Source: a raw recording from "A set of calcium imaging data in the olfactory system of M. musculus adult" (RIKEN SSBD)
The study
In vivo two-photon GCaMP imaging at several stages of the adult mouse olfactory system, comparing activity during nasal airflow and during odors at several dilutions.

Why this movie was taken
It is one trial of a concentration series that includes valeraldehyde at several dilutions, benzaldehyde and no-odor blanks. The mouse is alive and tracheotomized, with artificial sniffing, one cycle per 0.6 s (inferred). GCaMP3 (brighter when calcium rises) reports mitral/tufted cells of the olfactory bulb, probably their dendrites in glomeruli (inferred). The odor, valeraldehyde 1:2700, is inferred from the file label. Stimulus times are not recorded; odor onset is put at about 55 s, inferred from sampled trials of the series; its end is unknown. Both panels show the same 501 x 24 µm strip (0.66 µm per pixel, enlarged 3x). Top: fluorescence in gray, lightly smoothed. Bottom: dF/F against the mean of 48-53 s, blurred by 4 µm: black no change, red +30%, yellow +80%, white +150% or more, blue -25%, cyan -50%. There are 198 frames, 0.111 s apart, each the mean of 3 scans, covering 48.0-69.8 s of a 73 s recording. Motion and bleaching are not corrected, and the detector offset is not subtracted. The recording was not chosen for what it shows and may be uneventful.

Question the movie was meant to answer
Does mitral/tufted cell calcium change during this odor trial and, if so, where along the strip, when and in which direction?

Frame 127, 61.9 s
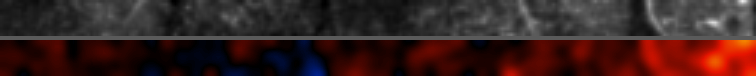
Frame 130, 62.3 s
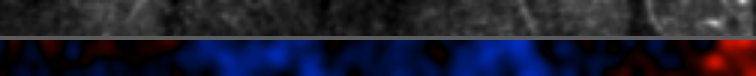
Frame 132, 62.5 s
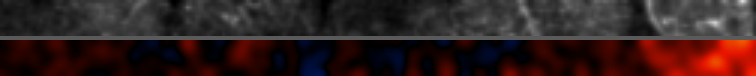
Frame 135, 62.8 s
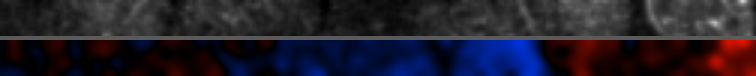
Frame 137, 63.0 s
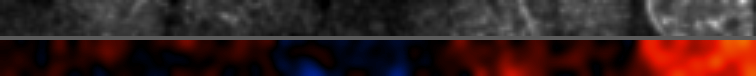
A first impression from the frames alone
The response skips one sniff, then small pulses grow over several sniffs. Seen: calcium last crests near 125% at 61.3 s, no crest appears at the expected 61.9 s, and it reaches about baseline near the gap by 62.3 s. It then crests at about 23% at 62.5 s and 40-45% by 63.2-63.7 s. Inference: odor simply washing out should give ever smaller pulses, not none, then small, then larger. A brief depression after odor offset (receptor adaptation, presynaptic or periglomerular inhibition, or an afterhyperpolarization) may recover while weak drive remains. Alternatively, odor may re-enter the airstream when the valve switches. Earlier notes left this growth unexplained.

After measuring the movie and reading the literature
Smell response pauses, then faint pulses return
When an odor probably switches off, one strongly responding patch of a mouse's smell center falls nearly silent for one sniff, then gives small sniff-timed pulses that grow for about a second and fade; leftover odor reaching the nose is the likeliest cause, but this recording cannot rule out brief suppression in the nose or brain.

What cannot be tested comes first: there is no valve, airflow, photoionization or sensory-axon record, so odor offset is inferred and the cause stays open.

One glomerulus at the right end of the strip answers valeraldehyde with large calcium pulses, one per artificial sniff. Near 61.3 s this stops. The next sniff brings almost nothing; the signal slides to about 6% above baseline at 62.3 s, crests at 22, 41 and 45% on successive sniffs, holds to about 66 s and fades. Fitted as one pulse per sniff, the sizes are 162, 2, 27, 51 and 57%, against a sniff-to-sniff scatter of 2.3. The empty sniff holds 0-22% depending on the assumed calcium decay, so 'nearly skipped' is safer than 'skipped'. The pump did not miss: neighbours keep beating. Motion, saturation, splicing and three-scan averaging cannot produce it.

The near-skip occurs in 2 of 3 valeraldehyde trials. At 1:8100 it is 194, 9, 41, 45, 54, mostly one step back. At 1:300 no sniff is skipped and the pulses stay high. After benzaldehyde, which hardly drives this glomerulus, small pulses appear. In the blank, weak pulses simply fade. Growth across several sniffs is clear only in this movie.

The tail ranks with dilution while the response during odor does not. With known incomplete clearance in a similar preparation (PMC6597857), residual odor after an odor-poor sniff is the favoured reading, about 48%; the first reader named it as an alternative. Several results weaken it. Dilution is confounded with trial order, one trial each. A step near 63.2 s is clear in only 1 of 4 odor trials. The blank lacks after-pulses but is brighter at rest and a poor control. Parts of the glomerulus stay near +50% during the pause.

Neural depression after offset remains about 32%. After benzaldehyde, neighbours that had been strongly driven lose their airflow rhythm and one regains it seconds later, and post-odor suppression of excited glomeruli is published (PMC13066794). Pause depth does not rank with prior drive here, but residual input at 1:300 could mask depression.

The record has no paper text and the probable source was not found in open PMC. Only the order of events, one near-silent sniff then growing pulses, was not met in the passages read; both ingredients are known. It would matter if odor measured at the nose fell steadily while these pulses grew.

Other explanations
1. Brief neural depression after offset (receptor adaptation, presynaptic or periglomerular inhibition, afterhyperpolarization) over a weak odor tail: about 32% as main cause, and it can coexist with delivery. For: in Bz100 a strongly driven glomerulus (325-440 px) has weak, phase-scattered rhythm after offset (2.7-5.5%, then 2.9%; 7.5% before odor) and is back to 7.4% by 66-69.8 s; 455-535 px stays below baseline (-18.5% gray) without rhythm. Against: 1 trial, other glomeruli; in G6 pause depth does not rank with prior drive, and it does not fall below baseline. A large residual input at 1:300 could mask depression there, so this evidence is weak.
2. Release from lateral inhibition or receptor antagonism at odor end: about 12%. For: in Bz100 G6's rhythm is small during odor (1.5%) against 9.1% in the blank. Against: in the valeraldehyde trials G6 is the dominant glomerulus.
3. Missed pump stroke: under 2%.
4. Normal-sized crest hidden by decay: under 3%; a small one (about 20%) is possible.
5. Motion, focus, saturation, averaging, display: under 3%.

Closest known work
Nearest opened: PMC6597857 (passages). Same: artificial inhalation, two-photon imaging, small transients just after odor, attributed to incomplete clearance in front of or inside the nose. Differs: 0.25 Hz, GCaMP6f; no near-silent sniff followed by growing pulses in the passages read. What is left as new is only that order of events.
Others, opened in passages:
- PMC13066794: mouse glomerular mitral/tufted calcium; odor-excited glomeruli suppressed after offset, PID-verified timing. Differs: a persistent inverted afterimage, not one sniff then regrowth.
- PMC6397952: mitral/tufted spikes sensitive to concentration steps between sniffs. Differs: controlled steps.
- PMC8059884: glutamate input to mitral/tufted dendrites that can return slowly after odor.
- PMC3578271: single juxtaglomerular cells with a calcium rise at offset.
- PMC8474650: bulbar adaptation and recovery with pulses 6 s apart.
- PMC7335155: antagonism in sensory neurons; bears on rival 2.

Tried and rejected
- Missed sniff: rejected by neighbouring glomeruli.
- Hidden normal-sized crest: rejected by pulse fit and injection; a small one not excluded.
- Motion, saturation, splicing, illumination: rejected.
- Averaging or sampling beat: rejected; at most 10% change in pulse height.
- A step at 63.2 s shared by all four odor trials, claimed in my first draft: withdrawn; clear in 1 of 4.
- 'Only this glomerulus stays active after 1:300', also in the draft: withdrawn; 325-440 px is +51% and 550-625 px +17% at 62-66 s.
- Valve switching alone: disfavoured by the blank, which is an imperfect control.
- Afterhyperpolarization as sole cause: disfavoured, not excluded.
- File 31: not available.

